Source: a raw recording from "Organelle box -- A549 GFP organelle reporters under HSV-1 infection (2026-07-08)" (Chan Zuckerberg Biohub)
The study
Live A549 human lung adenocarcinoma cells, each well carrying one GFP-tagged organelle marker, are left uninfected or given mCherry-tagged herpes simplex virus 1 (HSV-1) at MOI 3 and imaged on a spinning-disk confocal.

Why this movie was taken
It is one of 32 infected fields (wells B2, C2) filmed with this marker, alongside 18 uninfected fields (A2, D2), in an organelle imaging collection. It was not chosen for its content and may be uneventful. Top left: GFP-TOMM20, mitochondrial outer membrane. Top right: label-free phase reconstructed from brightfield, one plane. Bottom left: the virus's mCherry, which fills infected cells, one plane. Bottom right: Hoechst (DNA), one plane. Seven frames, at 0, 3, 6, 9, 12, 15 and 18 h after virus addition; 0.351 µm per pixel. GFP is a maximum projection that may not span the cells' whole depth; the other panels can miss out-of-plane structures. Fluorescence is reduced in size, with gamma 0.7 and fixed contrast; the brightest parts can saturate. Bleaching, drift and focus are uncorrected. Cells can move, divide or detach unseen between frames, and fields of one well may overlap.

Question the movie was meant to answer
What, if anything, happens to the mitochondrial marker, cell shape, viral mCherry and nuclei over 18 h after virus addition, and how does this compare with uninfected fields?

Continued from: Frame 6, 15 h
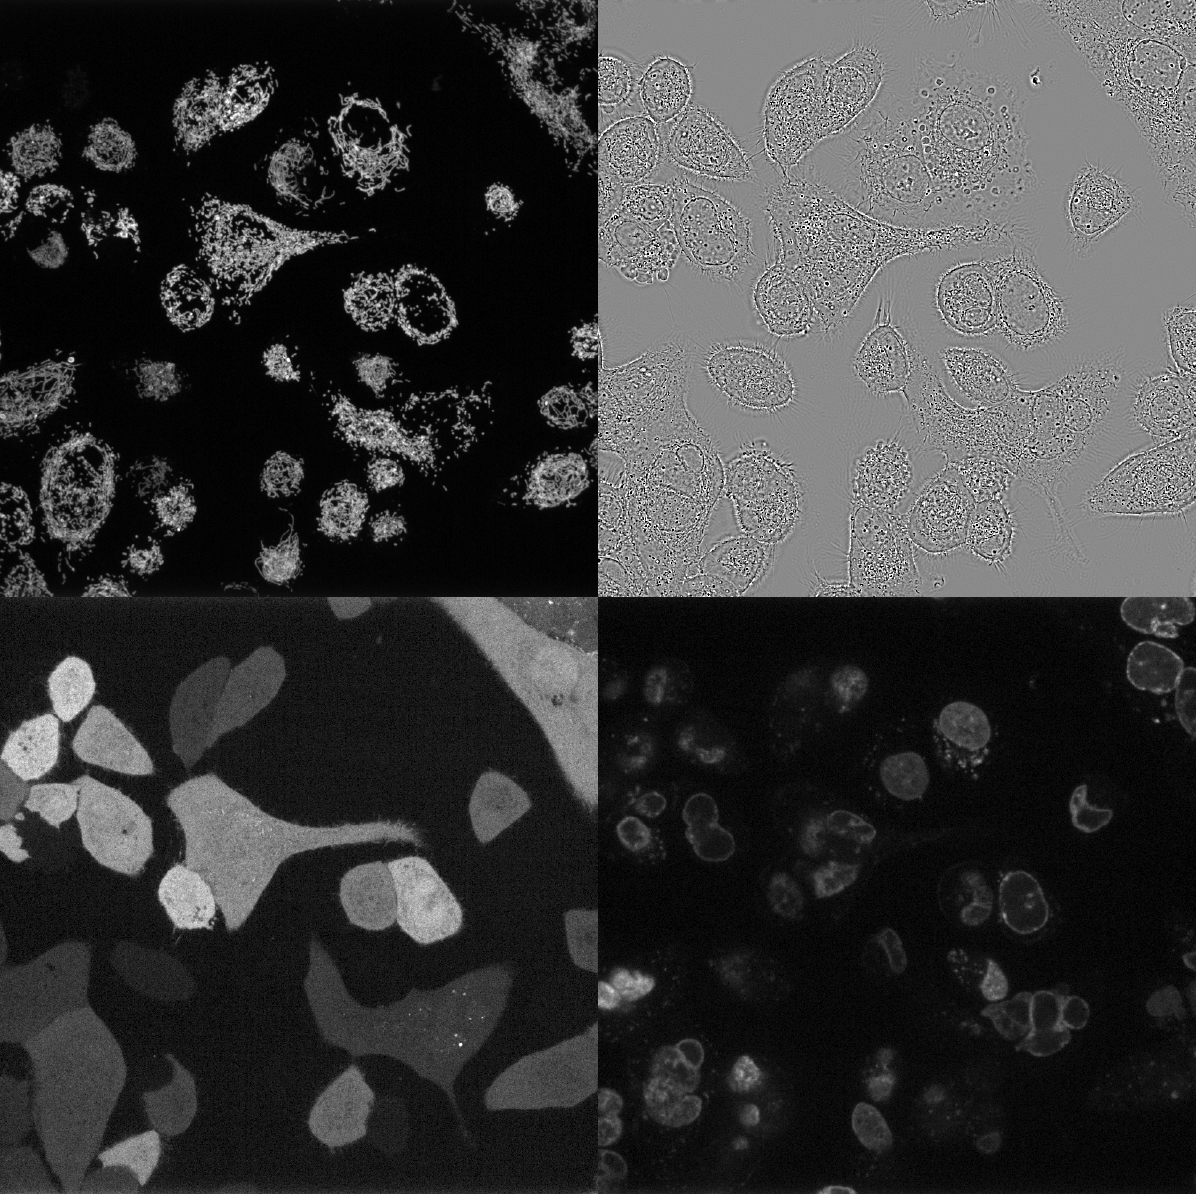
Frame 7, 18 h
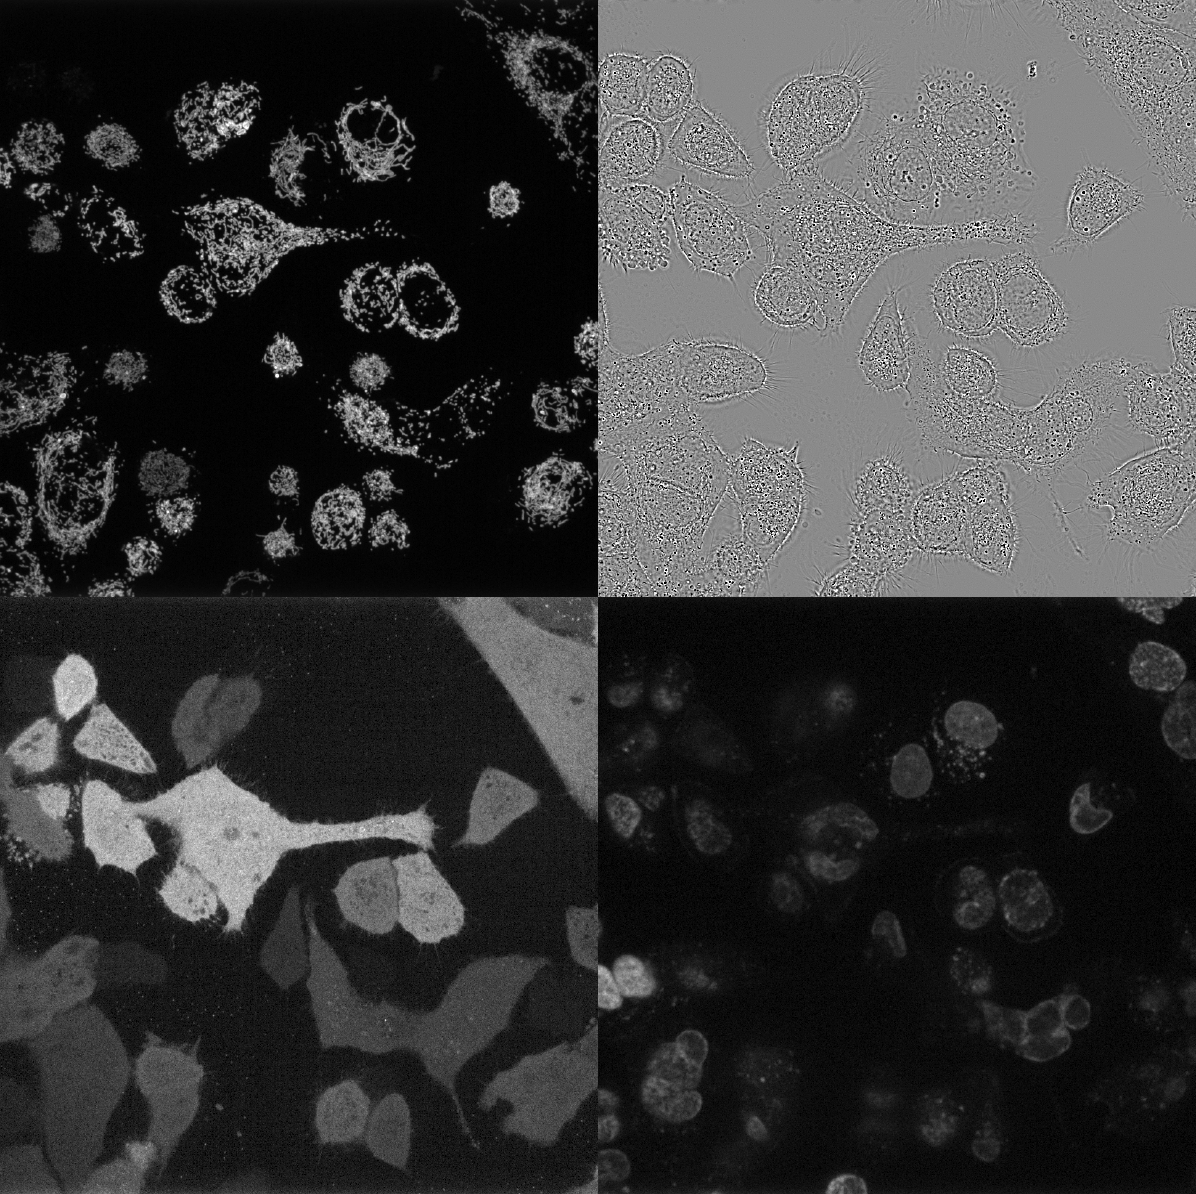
Cell fusion is probably still extending. The broad body and its left neighbour, divided by a clear gap at 15 h, are now joined by a continuous mCherry bridge as bright as the cells themselves. Their similar brightness does not test sharing, because they were already nearly matched at 12 and 15 h; the bridge is the evidence, and close overlap is not excluded. The rounded cell beside the body still keeps a boundary.

Reporter onset remains staggered: several contracted cells are newly or still only faintly positive, and the blebbing cell in the left-hand cluster has gone from barely detectable to plainly positive. Meanwhile several cells have dimmed by about a sixth to a third, including the first positive cell, its partner, the upper-right mass and a cell in the upper-left cluster, while the broad body kept brightening. Falling synthesis, leakage or a change in the plane sampled could explain this; uniform bleaching alone does not. Another upper-left cell is riddled with mCherry-excluding spaces, probably vacuoles. Most infected cells still hold their mCherry, so widespread lysis has not begun.

The left-edge cell's long threads have mostly become short pieces, fitting delayed breakup, yet the dim lower-left body shows more elongated mitochondria, so fragmentation is not uniform or one-way. Both mCherry-negative cells with Hoechst specks keep threads.

Several rimmed nuclei now look mottled, including the first positive cell's; focus could explain this. Cell cover has ended at about 68%, whereas uninfected sheets are now nearly complete, so the retraction goes with infection.

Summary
HSV-1 expresses and copies its genome in the nucleus, while TOMM20 marks mitochondria that normally balance fusion against fission. At 0–3 h the A549 sheet was nearly confluent, with some already lobed nuclei and no detectable mCherry; one cell was in mitosis at 3 h. Mitochondria lengthened to a peak at 6 h, when one cell first expressed mCherry with its network intact and the sheet began to loosen. At 9 h that cell's network had broken into rods and dots, expression appeared unevenly elsewhere, retraction became clear and two rounded cells were probably mitotic. By 12 h broad multinucleate bodies with even mCherry suggested cell fusion, and dim-centred nuclei became commoner, consistent with replication compartments displacing chromatin. By 15 h reporter had risen widely, fragmentation peaked and rimmed nuclei were clearest. At 18 h a bridge linked two bright bodies, several earlier-positive cells had dimmed, and most infected cells still held their mCherry.

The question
Compared with three uninfected fields, four changes go with infection. First, mCherry appeared at 6 h and spread unevenly from 9 to 18 h, while uninfected fields stayed at background. Second, cells retracted: cover fell from about 86 to 68% here, and to 54–56% in two other infected fields, while uninfected sheets grew from 67–85% to 95–100%. Third, mitochondria changed in two phases. Small fragments fell from about 21% of the network at 0 h to 14% at 6 h, then rose to 29% at 15 h; two other infected fields followed the same dip and rise, while uninfected fields drifted only from 20–23% to 25%. The early lengthening is therefore the larger difference from controls, and late fragmentation exceeds them only modestly. Fourth, nuclei with hollow, rimmed DNA appeared by 9–15 h and were not seen in uninfected fields. Lobed or clustered nuclei, perinuclear Hoechst specks, mitosis and fading Hoechst occur without virus. Probable syncytia appeared from 12 h, but membrane opening was not seen. The fields come from few wells, so these are consistent associations rather than independent replicates.

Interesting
Mitochondria lengthen before they break. The 6 h lengthening involves mostly mCherry-negative cells, so it may be an early viral effect or a response to exposure. Other work reports both elongation [PMC9262197] and fragmentation [PMC8609356] in HSV-1 infection; different stages or cell types could reconcile them. Breakup timing varies: the first positive cell kept its network at 6 h and lost it by 9 h, whereas the lower-right mass had short rods with barely detectable mCherry at 12 h. Moderate confidence. Test: track single cells every 10 minutes with inactivated-virus controls, block viral DNA replication, or inhibit DRP1.

Fusion seems selective. The first positive cell and its partner touched from 9 to 18 h yet kept a sharp step in mCherry, while a bridge closed a clear gap between other cells in three hours. Glycoprotein levels or membrane contact could differ. The boundary is convincing; the cause is a guess. Test: mix cells with two cytosolic dyes, add membrane labelling, and block gB or gH.

Two adjoining cells stayed spread, threadlike in their mitochondria and mCherry-negative through 18 h amid infected neighbours. Their perinuclear Hoechst specks are probably dye in vesicles and not a clue to resistance, since similar specks gather in many uninfected cells. They may have escaped infection or silenced the virus. Low confidence: two cells. Test: stain for incoming viral genomes, ICP4 and PML, and label specks with LAMP1.

